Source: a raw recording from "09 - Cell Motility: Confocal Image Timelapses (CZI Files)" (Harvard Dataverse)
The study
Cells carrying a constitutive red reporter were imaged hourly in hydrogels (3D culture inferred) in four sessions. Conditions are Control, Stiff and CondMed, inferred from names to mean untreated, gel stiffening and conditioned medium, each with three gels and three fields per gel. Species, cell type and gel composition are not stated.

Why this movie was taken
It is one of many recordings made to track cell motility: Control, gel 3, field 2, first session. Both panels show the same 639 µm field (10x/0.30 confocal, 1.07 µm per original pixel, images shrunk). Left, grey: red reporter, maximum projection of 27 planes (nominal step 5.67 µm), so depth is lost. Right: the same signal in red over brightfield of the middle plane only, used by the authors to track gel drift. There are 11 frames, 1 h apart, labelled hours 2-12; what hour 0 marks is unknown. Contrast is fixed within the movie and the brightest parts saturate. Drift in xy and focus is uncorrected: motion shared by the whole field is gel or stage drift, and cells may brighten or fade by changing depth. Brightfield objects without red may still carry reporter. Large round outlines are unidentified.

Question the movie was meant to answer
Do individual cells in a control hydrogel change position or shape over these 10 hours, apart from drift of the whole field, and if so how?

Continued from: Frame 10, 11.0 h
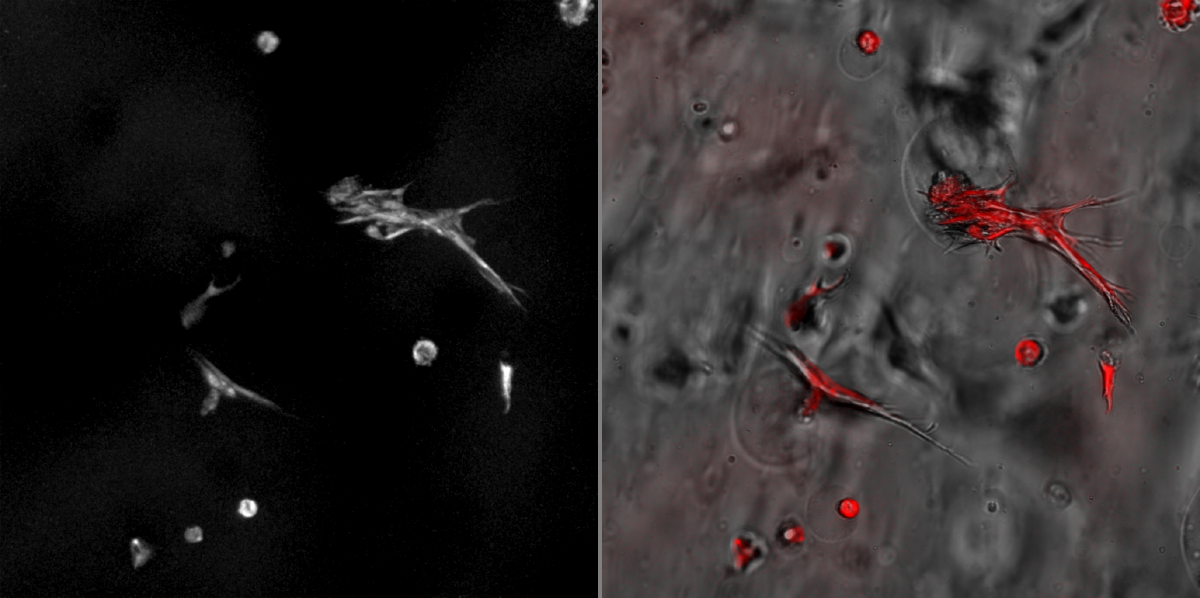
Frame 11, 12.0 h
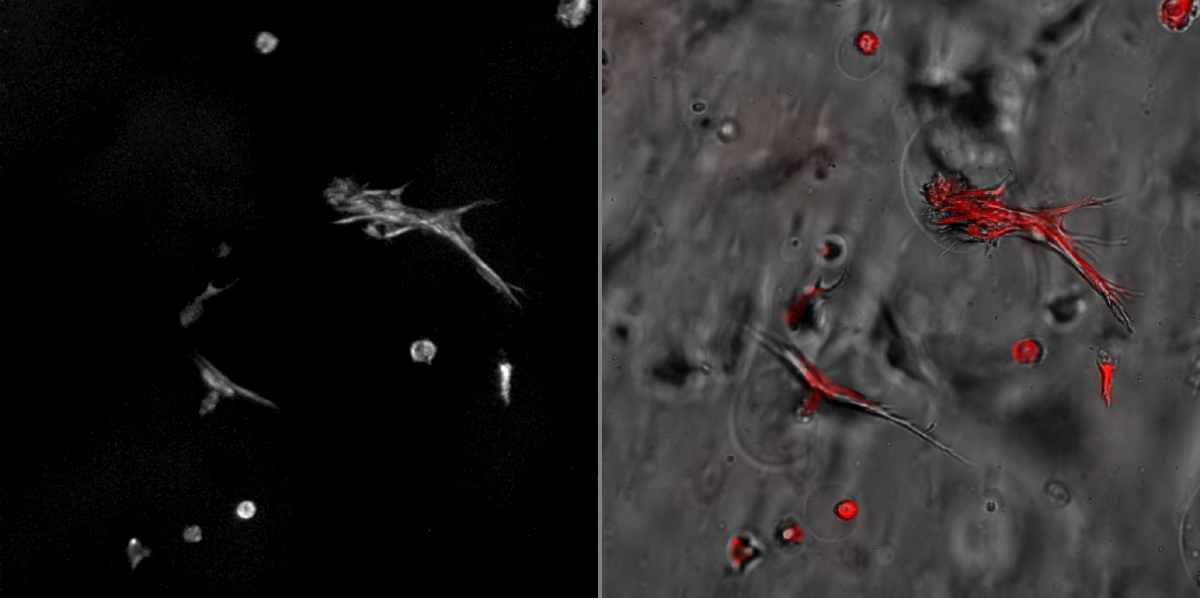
The tapered cell pulls in more of its tail this hour, while the other cells mostly hold their shape and none travels. Beyond about 1-2 µm of shared drift, its hooked tail tip disappears and the reporter ends roughly 7 µm closer to a body that moves by only a micrometre or so; brightfield shows the tail about 5 µm shorter too. The tail was bright before, so dimming is a poor explanation, and last hour's loss of the thread now looks like real withdrawal. Actomyosin contraction or damage could drive it.

The largest structure keeps its branch points and taut margin. A fine spike at the ragged tuft shortens in brightfield as well as reporter, and the lower arm's side branch shows a thin thread about 10-15 µm beyond its earlier end, from regrowth or refocusing. The spindle's reporter shortens again, while its brightfield tip stays put, so dimming explains that. The small cell above the forked one loses about half its remaining reporter, far more than the round cells, so it is probably leaking or leaving the imaged depth. The central round cell's lower edge looks more angular, perhaps from a small bleb or new protrusion.

Over the ten hours, these control cells remodel tips around anchored bodies, with no clear migration.

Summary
These reporter-expressing cells, apparently embedded in a hydrogel, form two populations that persisted from 2 to 12 h. Spread cells keep long processes in the gel, while compact cells stay round. In other 3D gels, fibroblasts migrate by elongating, attaching, moving the body and then releasing the rear [PMC3857815]. Here, tips changed without carrying bodies forward.

The largest structure, one cell or several, extended its leading spike by about 20 µm at 3 h, largely kept it to 9 h and drew it back at 10-11 h. Its upper edge straightened into a persistent margin at 6 h, its upper arm thinned and beaded from 7 h, and its lower-flank spike withdrew at 9 h, probably by local grip loss, as its ragged tuft rounded up. The forked cell's longer prong lengthened at 5 h, retracted at 6 h and grew again from 8 h, ending longer. The tapered cell lengthened its tail until about 6 h, held it as a fine thread to 10 h and withdrew it at 11-12 h, while its opposite edge spread a few micrometres.

The spindle's sharp brightfield tip drew back by 7 h, but from 9 h reached roughly its 2 h position again. A faint thread stayed visible along the same path, so refocusing is more likely than retraction and regrowth.

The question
The movie answers this partly. Individual cells do change shape: the leading spike (2, 5 and 11 h), the flank spike (present at 7 h, absent at 10 and 12 h), the forked cell's prong (6 versus 10 h) and the tapered tail (8 versus 12 h) change while nearby bodies and branch points hold. No body clearly changes position. After shared shifts are removed, most bodies and branch points stay within about 2 µm, and the largest offsets, about 4 µm, do not build into travel.

Migration beyond drift is therefore not evident in the plane, but depth movement is lost in the projection. Refocusing and dimming, which at 10 and 12 h affects the whole field, also leave changes in thin processes uncertain. One control field cannot show how all control gels behave or how stiffening matters.

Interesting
1. *A lasting taut edge.* The largest structure straightens its upper margin at 6 h and keeps it to 12 h, while its opposite flank loses a spike. Unequal adhesion could redistribute contractile tension. Confidence is moderate in the shape change, low in the cause. Myosin inhibition, edge laser cutting and adhesion imaging would test it.

2. *Reporter lost from some cells only.* The small cell above the forked one loses about three quarters of its reporter and the lowest compact cell about half, while the other round cells keep most of theirs. Two granules of the tapered cell lose theirs abruptly, at 7 and 9 h. Bleaching should affect all cells; leakage from damaged cells or movement in depth could explain it. Confidence is high in the loss, low in the cause. A membrane-integrity dye and the separate planes would test it.

3. *Processes seen with little or no reporter.* The spindle's process and, from 7 to 10 h, the tapered tail extend beyond their detectable reporter. A fine process between the largest structure's arms is faint in brightfield from 2 h and sharper from 7 h. They could be cytoplasm-poor extensions, retraction fibres or matrix strands. Confidence is moderate that they exist, low on identity. Membrane and actin labels with faster, depth-resolved imaging would distinguish them.

